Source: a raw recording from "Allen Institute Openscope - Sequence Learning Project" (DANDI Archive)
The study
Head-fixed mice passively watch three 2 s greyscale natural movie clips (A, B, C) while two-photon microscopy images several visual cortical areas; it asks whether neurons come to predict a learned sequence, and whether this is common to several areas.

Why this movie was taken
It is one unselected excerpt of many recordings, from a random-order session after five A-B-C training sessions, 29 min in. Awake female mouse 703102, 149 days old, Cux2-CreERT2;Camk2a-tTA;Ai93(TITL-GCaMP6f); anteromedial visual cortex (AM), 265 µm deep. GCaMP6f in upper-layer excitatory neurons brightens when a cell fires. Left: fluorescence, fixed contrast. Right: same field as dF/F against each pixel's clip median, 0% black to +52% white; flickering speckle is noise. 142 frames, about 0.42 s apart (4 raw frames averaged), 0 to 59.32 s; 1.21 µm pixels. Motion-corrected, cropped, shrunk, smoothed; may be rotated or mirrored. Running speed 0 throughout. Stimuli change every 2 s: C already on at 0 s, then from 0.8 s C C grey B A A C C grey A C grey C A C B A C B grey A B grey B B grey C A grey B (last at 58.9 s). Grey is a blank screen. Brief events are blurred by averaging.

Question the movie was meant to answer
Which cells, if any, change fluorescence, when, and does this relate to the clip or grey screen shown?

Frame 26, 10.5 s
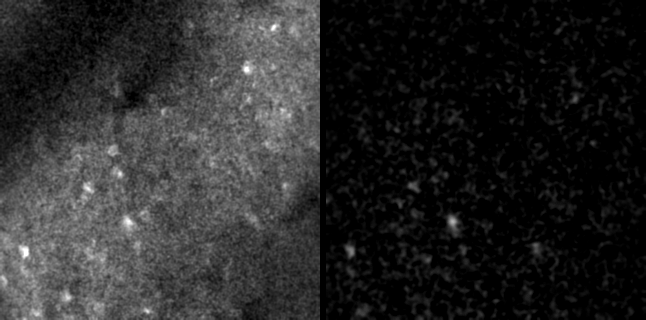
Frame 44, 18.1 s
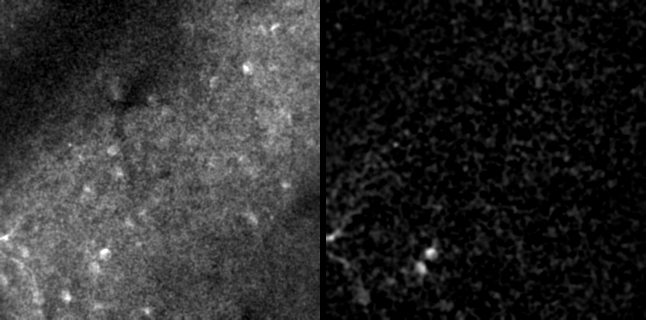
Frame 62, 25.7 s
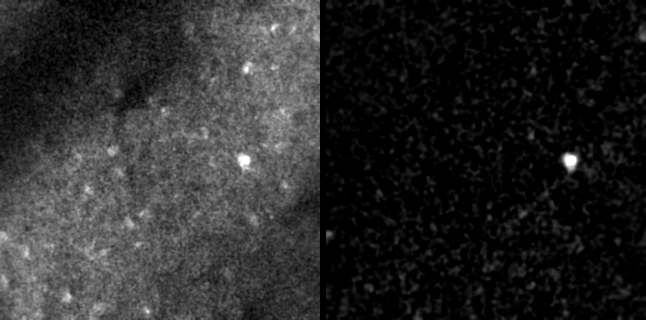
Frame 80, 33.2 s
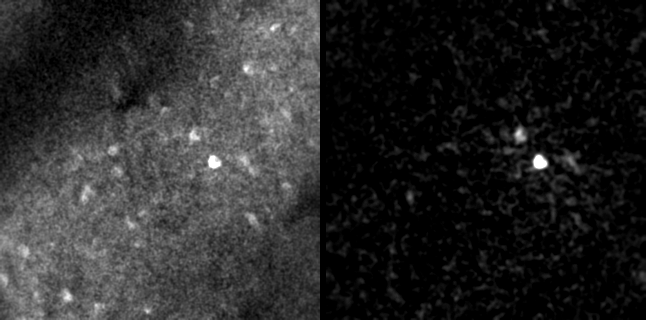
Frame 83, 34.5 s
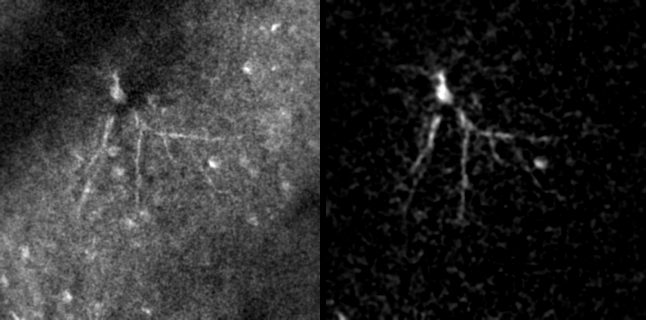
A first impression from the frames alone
The central A site looks like two touching neurons that fire in order within clip A: upper first, lower later. Seen: early in A (33.2 and 41.2 s, 0.4 s in; 55.5 s, 0.7 s in) the signal centre sits about half a soma higher than later in A (10.1, 20.2, 42.1 and 42.5 s, 1.3 to 1.7 s in). At 33.7 s it is elongated across both positions, as if caught in mid handover. Tissue movement is a poor explanation: the right-of-centre neighbour does not move between 33.2 and 33.7 s, nor does the shadowed soma between 41.2 and 42.1 s. The notes raised two somata as a possibility but did not link position to time within A. Inference: two overlapping cells tile successive moments of one clip, so the 'one reliable A cell' with variable latency and strength may be two cells mixed in different proportions. That would also change how its context dependence is read. A soma and its own dendrite base filling at different times is the main alternative.

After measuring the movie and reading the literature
Two touching neurons fire at different clip moments
A spot in one mouse's visual cortex that looked like one cell responding to a movie clip is very probably two overlapping cells, one usually firing about half a second into the clip and the other about 0.9 seconds in, with the same order in three one-minute recordings spread over six days.

Clip A evokes calcium transients at a site near the centre of this AM field. The first reader proposed two neurons, upper early and lower late. The pixels agree, with two limits first: contact between the cells needs a z-stack that is not available, and everything rests on one pair in one mouse.

In the main movie the signal centre is at y about 134-135 px when seen early in A (33.2, 41.2, 55.5 s) and 140-141 later (9.7, 19.8, 41.7-42.5 s), a shift of about 8 µm with fit errors below 1 px. Frame motion never exceeds 0.3 px. Each part lights without the other: lower at 9.7 and 19.8 s, upper at 33.2 and 55.5 s. The two halves of the site are nearly uncorrelated, whereas the same split gives 0.71-0.97 in eight of ten other active sites. One of the other two dissociates too and may be another overlapping pair.

The same cells were found in two other sessions, six days and one day earlier. Over 24 A presentations the upper source was detected 17 times, peaking at 0.34-0.67 s, and the lower 8 times, at 0.64-1.27 s; in the 5 with both, the lower was always later. Without spill-over subtraction it is 6 later, 2 tied and none earlier of 8 pairs; the held-out sessions alone give p=0.014. Blind factorisation, not told the time, returns two soma-sized, overlapping sources with these time courses.

Against a strict order: in the fixed-order session alone the effect is not significant, with only two lower-cell responses, and the upper cell fired once at A+1.2 s and once in B. 'Handover' is therefore a difference of preferred time, not an event in every presentation; most presentations show one cell or neither. Averaging to 0.42 s hides finer structure and could itself make the intermediate frame at 33.7 s.

A single neuron with a slowly filling dendrite fits poorly, because the parts dissociate and their amplitudes are uncorrelated, while the shadowed soma with its thick process stays coherent. Clip-locked motion would move other cells too. Bleed-through from another plane remains possible and would still leave two cells.

The practical consequence holds: one ROI here would look like one A cell with wandering latency and strength. The effect of the preceding clip was not tested.

The cause of the timing is untested. Visual neurons are known to respond in brief episodes at cell-specific times in a movie, in V1 (PMC8397750) and in AM-PM (PMC10619982), and contamination by neighbours is a known problem (PMC8815790). No source paper was found. This is a clean new case of a known kind.

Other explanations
1. One soma and its own dendrite base filling at different times: about 4%. Against: each part lights without the other; both are soma-sized and ring-like; amplitudes uncorrelated; halves of the shadowed soma, which has a visible thick process, correlate at 0.94-0.98. For: no z-stack.
2. Clip-locked tissue motion, lateral or axial: about 2%. Against: shifts at most 0.3 px, other somata stable, and the late-minus-early change is a local dipole in two sessions (weak in rec_16015768) with no field-wide pattern.
3. Bleed-through from another imaged plane, so one 'cell' lies at another depth: about 5%. The record says multi-plane imaging. Two cells would remain, but not touching. Not testable here.
4. Processing: about 1%. Motion correction, shrinking and smoothing cannot create two independent time courses at one site and not at its neighbours. Averaging four raw frames (0.42 s) blurs latency and can produce ties and the 'mid-handover' frame. Median subtraction and saturation do not explain the shift. One-minute excerpts limit the counts.
5. Special 'tiling' or sequence circuitry between the two: no evidence. One pair and uncorrelated amplitudes give no support.

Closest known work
Nearest: PMC8397750 (opened at passages). V1 L2/3 neurons respond to natural movies in brief episodes (median 0.66 s), precise in time but variable in gain over weeks, and ordered by latency across cells. Same: timing within a clip, variable strength, stability over days. Differs: V1, no overlapping pair. Left as new: only this one pair in AM.
PMC10619982 (opened at passages): most LGN, V1 and AM-PM neurons have movie-fields at particular segments. Same: area AM, movie-locked firing. Differs: Neuropixels, no micro-anatomy.
PMC8815790 (opened at passages): neighbouring cells contaminate ROI traces; NMF unmixing. Same: the mixing problem. Differs: a method, not this site.
PMC4974656 (opened at passages): nearby V1 cells have weakly similar tuning. Same: shared preference. Differs: gratings, V1.
PMC8397766 (abstract only): drift of movie responses.

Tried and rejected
NMF on the main movie with a wide window did not separate the sources (neighbour and one merged site); a tight crop did. One NMF run failed on a software argument. NMF forced to two components also splits most control patches, but into neighbours, processes or background rather than two soma-sized parts as far as position and size show, so the halves correlation is the better control. The within-trial Wilcoxon test is at its floor with 5 pairs (p=0.0625). Whether two adjacent A cells exceed chance could not be judged: about 4 of 72 peaks responded to at least two A presentations and nothing else, by a lax count. Dependence on the preceding clip was not tested.

